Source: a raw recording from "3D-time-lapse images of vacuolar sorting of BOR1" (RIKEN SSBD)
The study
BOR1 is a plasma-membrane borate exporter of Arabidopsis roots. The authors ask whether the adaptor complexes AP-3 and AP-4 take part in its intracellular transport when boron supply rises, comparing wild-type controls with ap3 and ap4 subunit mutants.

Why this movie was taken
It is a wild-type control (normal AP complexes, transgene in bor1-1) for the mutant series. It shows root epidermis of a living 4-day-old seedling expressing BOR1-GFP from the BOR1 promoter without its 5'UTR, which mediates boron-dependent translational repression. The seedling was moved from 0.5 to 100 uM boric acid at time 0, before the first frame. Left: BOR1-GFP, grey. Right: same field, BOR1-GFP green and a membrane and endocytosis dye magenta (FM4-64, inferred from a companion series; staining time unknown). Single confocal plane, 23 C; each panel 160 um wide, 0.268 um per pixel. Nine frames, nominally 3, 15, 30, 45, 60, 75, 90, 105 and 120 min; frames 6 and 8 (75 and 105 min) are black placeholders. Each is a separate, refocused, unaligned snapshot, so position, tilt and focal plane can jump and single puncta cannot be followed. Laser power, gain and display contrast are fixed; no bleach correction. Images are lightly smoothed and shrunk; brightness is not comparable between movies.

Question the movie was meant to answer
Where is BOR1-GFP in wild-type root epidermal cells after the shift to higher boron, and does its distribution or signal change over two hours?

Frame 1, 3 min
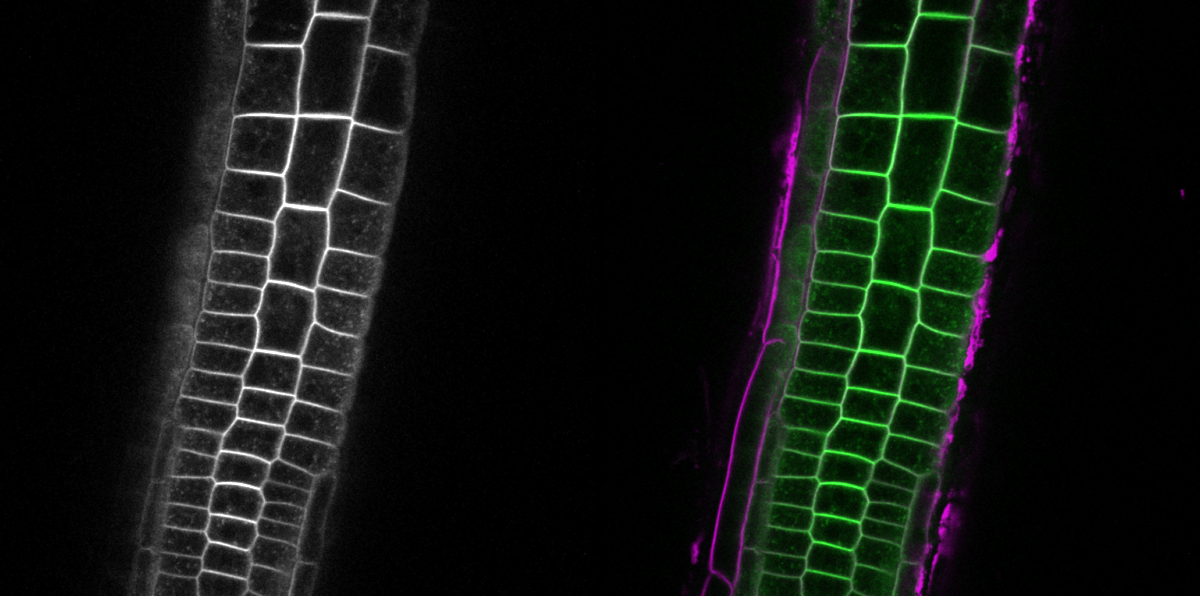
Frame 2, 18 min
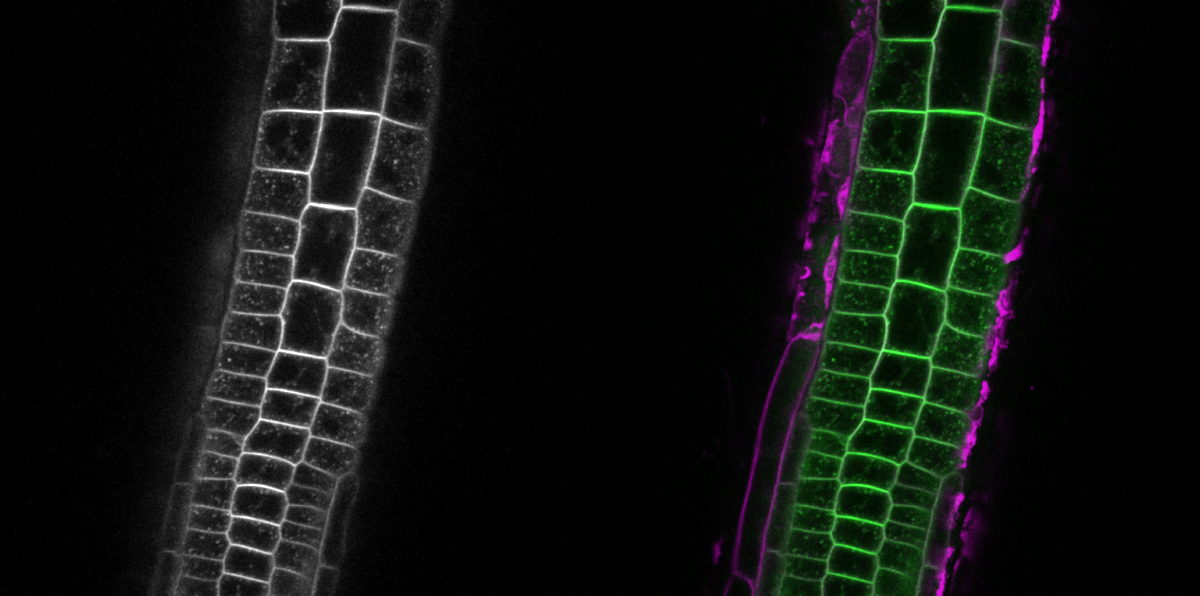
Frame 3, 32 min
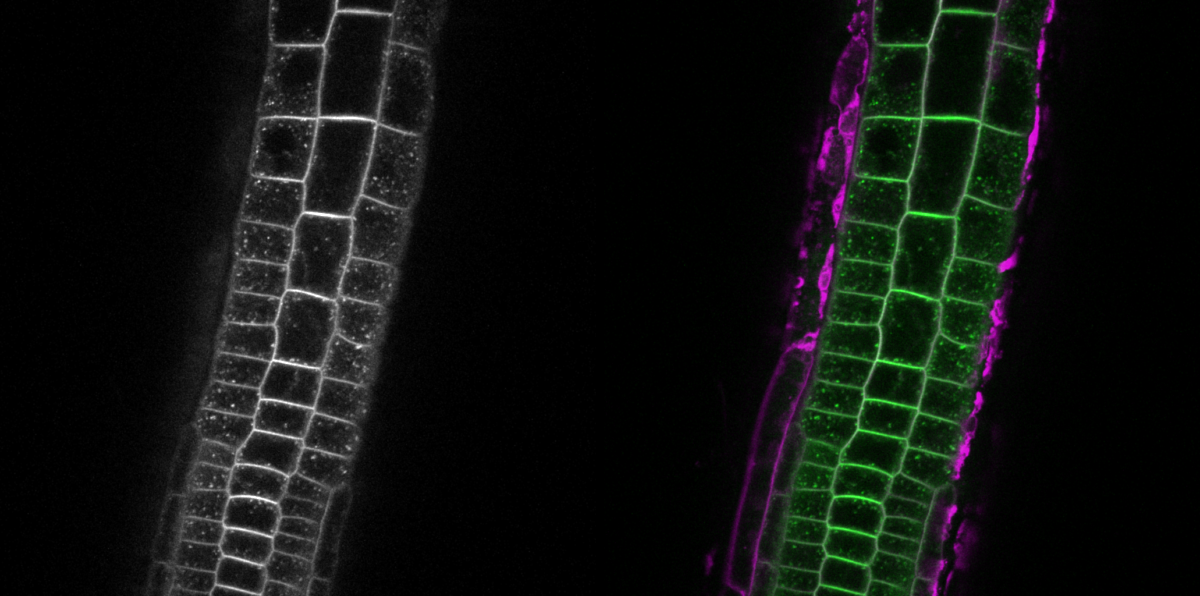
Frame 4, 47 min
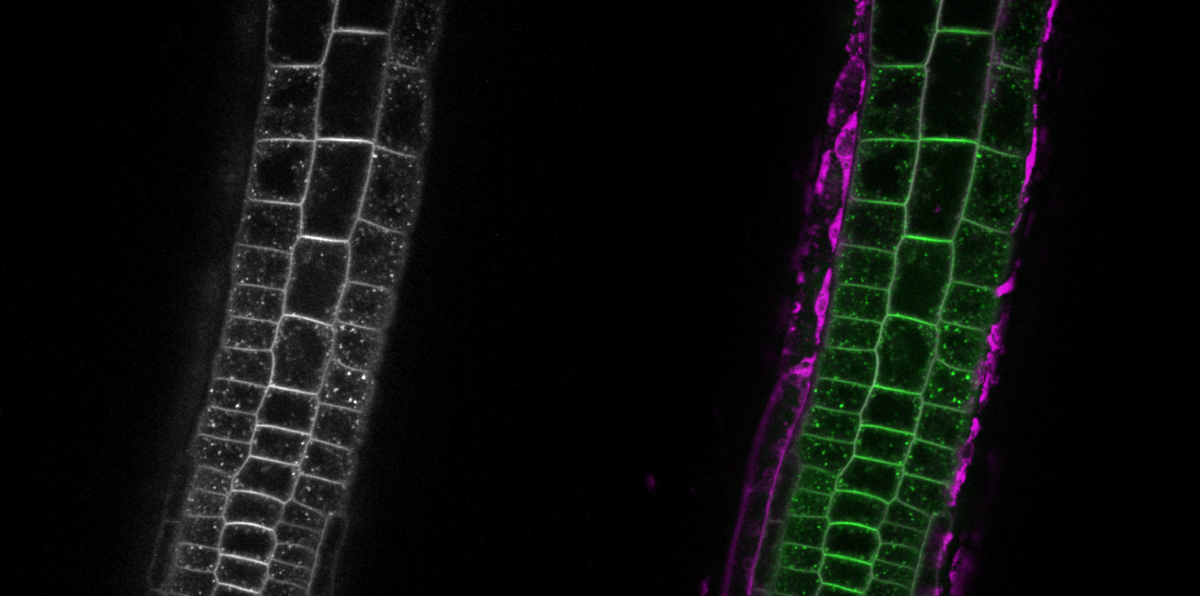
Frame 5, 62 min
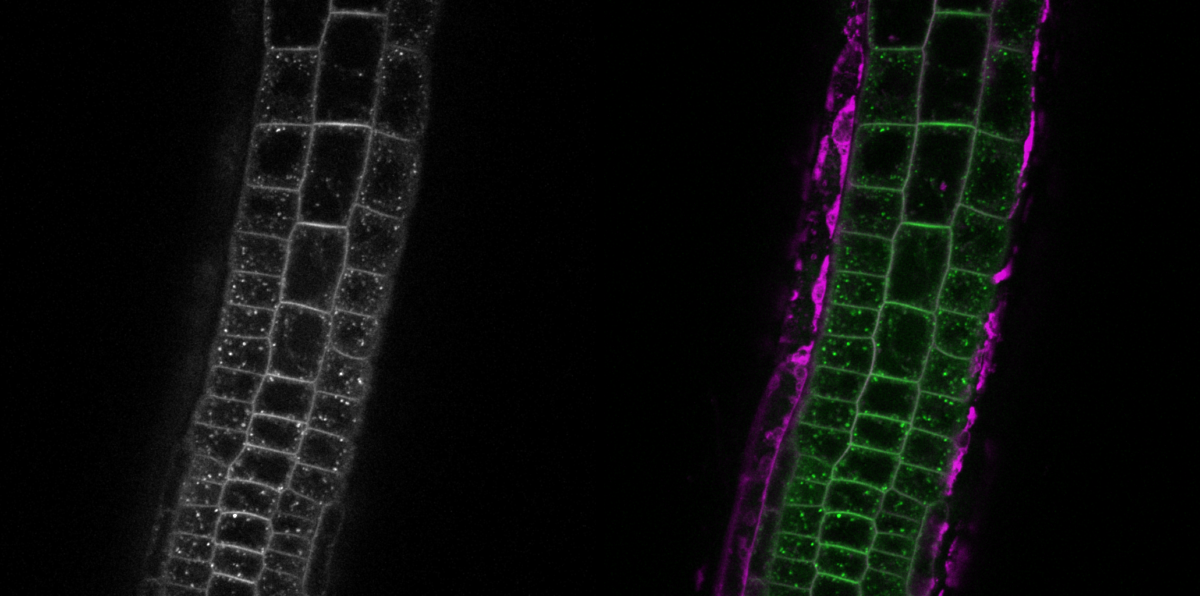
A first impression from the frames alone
Side walls appear to lose BOR1 before cross-walls, so a cross-wall bias grows during removal. Frames: at 3 min BOR1-GFP strongly marks both side walls and cross-walls around central cells. From 47 to 62 min many side walls look dim and dye-dominated, while central cross-walls and several flanking cross-walls keep clearer BOR1-GFP. At 120 min side walls are mostly FM4-64, while thin BOR1-GFP lines remain on cross-walls. A flanking cross-wall has two flanking-cell membranes, whereas a side wall has one membrane from each file, so a simple file difference in amount predicts a side wall at least as bright as a flanking cross-wall. A side wall that becomes dimmer than both suggests domain-specific endocytosis, or recycling and new delivery biased to cell ends. This is inference. FM4-64 is stronger on side walls throughout, so colour balance in the merge exaggerates the contrast and raw GFP must decide. Wall tilt is a rival explanation.

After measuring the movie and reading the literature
Side walls do not clearly lose BOR1 first
In this one root, after boron rises, the boron exporter fades from side walls at about the same pace as from the end walls of neighbouring files for 90 minutes; the apparent early loss at side walls can be accounted for by brighter, display-clipped central end walls and a dye that stains side walls more.

Tests missing first: no z-stacks, unclipped raw data, wild-type replicate or photoconvertible BOR1 were available, so removal and delivery cannot be separated. Two results lean against my reading: a side-wall deficit at 120 min, and lower side-wall than flank retention in the ap3b-1 root.

BOR1 exports borate and leaves the plasma membrane when boron is plentiful. The first reader proposed that side walls lose it before cell-end walls. I followed 11 central cross-walls, 20 side-wall segments and 25 flanking cross-walls in one root.

The seen part is modest. Central cross-walls exceed side walls 1.7-fold at 3 min, 2.2-fold at 47 and 1.35-fold at 91 min. All 20 side segments retain less than their own cells' cross-walls at 32 min, but 1 of 20 at 91 min.

The decisive test is whether side walls fall below flanking cross-walls too. They fall below both classes in 8, 11, 9 and 0 of 20 segments at 32, 47, 62 and 91 min; the side to flank ratio is 1.04-1.11 with every interval including 1. An injected 30% loss was detected, a 15% loss was not. So a large side-wall effect is excluded to 91 min, a small one is not.

At 120 min 14 of 20 are below flanks, 17 of 20 after dye normalisation. Signal is then near background. Dye-normalised paired counts also lean below flanks earlier (12 to 16 of 20), and per unit dye side walls are below flanks from the start (1.53-fold at 3 min). In ap3b-1, side walls are below flanks in 23 to 25 of 26 to 30 segments at 32-62 min from the 18 min reference, but below both classes in only about half.

Image processing could produce much of the impression. Display contrast clips 8 of 11 central cross-walls at 3 min and 4 of 11 still at 32 min, hiding their early loss. From 32 min, side and central cross-walls fall alike to 62 min (ratios 0.95 and 1.00). Dye is 1.6 times stronger on side walls than flanks, so they turn magenta first in the merge: 94% against 20% of pixels at 120 min, with display GFP 40 and 42. The movie is a single plane, lightly smoothed; nothing was projected.

File differences averaged at shared walls remain an inference, since the two membranes are unresolved. Brighter end walls are known (PMC4950145), as is the loss (PMC8136889). I did not find the source paper. Nothing new is established; a small or late side-wall deficit, or an end-wall lag in elongating central cells (S/CC 0.71-0.73, a check, heavily clipped), stays open.

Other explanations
1. Faster removal from side walls (about 10%). For: below CC in 20 of 20 at 32 min; below F in 14 of 20 at 120 min; below F in ap3b-1. Against: below both in at most 11 of 20 in wild type to 91 min, 0 of 20 at 91; not below both beyond about half of segments in ap3b-1. A loss of 15% or less would be missed.
2. Delivery or recycling biased to cell ends (about 7%). Would keep F and CC above S. Not seen to 91 min; the 120 min deficit against F would fit, but signal is near background and CC does not share it (8 of 20 S below CC).
3. Tilt or refocus (about 5% as main cause). Dye CC/S stays 0.67-0.83 and F/S 0.58-0.66, so tilt change is modest; z-stacks do not exist here.
4. Bleaching (about 3% as main cause). Would act alike on classes in one plane; it cannot be separated from degradation in the total decline.

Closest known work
Nearest: PMC4950145 (passages opened). Same: BOR1-GFP somewhat enriched at apical and basal sides; even the non-polar marker PIP2-GFP is strongest at transversal walls, attributed to abutting membranes. Differs: no boron-induced loss compared between walls in the passages read. 
PMC8136889 (passages opened). Same: BOR1-GFP loss within 60-90 min of 100 uM boron in root epidermis. Differs: no side versus end comparison in the passages read. 
PMC3954168 (passages opened): BOR1-GFP in tobacco BY-2 cells about 5-fold denser on walls between cells; half-life 62 min after a lag; no loss by face in the passages read. 
PMC4737877 (passages opened): polarity on transverse walls normalised to FM4-64. 
PMC4513926 (abstract only): PIN2 abundance and trafficking differ between hair and non-hair files; a lead only. 
Left as new: nothing established; only a wall-by-wall null comparison in one root.

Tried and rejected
First measurement took the right panel as starting at pixel 600; it starts at 604. The dye was displaced 4 pixels sideways, which hit vertical walls most: side-wall GFP at 3 min read about 0.20 instead of 0.33, CC/S reached a false 4.15 and dye-normalised S/F a false 0.69-0.82. Discarded. Automatic segmentation over-split cells. Mutant junctions were drawn on the old offset, then snapped and measured with the right one. An earlier draft said clipped-wall counts came; the valid ones are checks. The bootstrap treats segments of one root as independent, so intervals do not cover root-to-root variation. Tests that could not be run: tilt-corrected z-stacks, unclipped raw data, wild-type replicates, photoconversion.

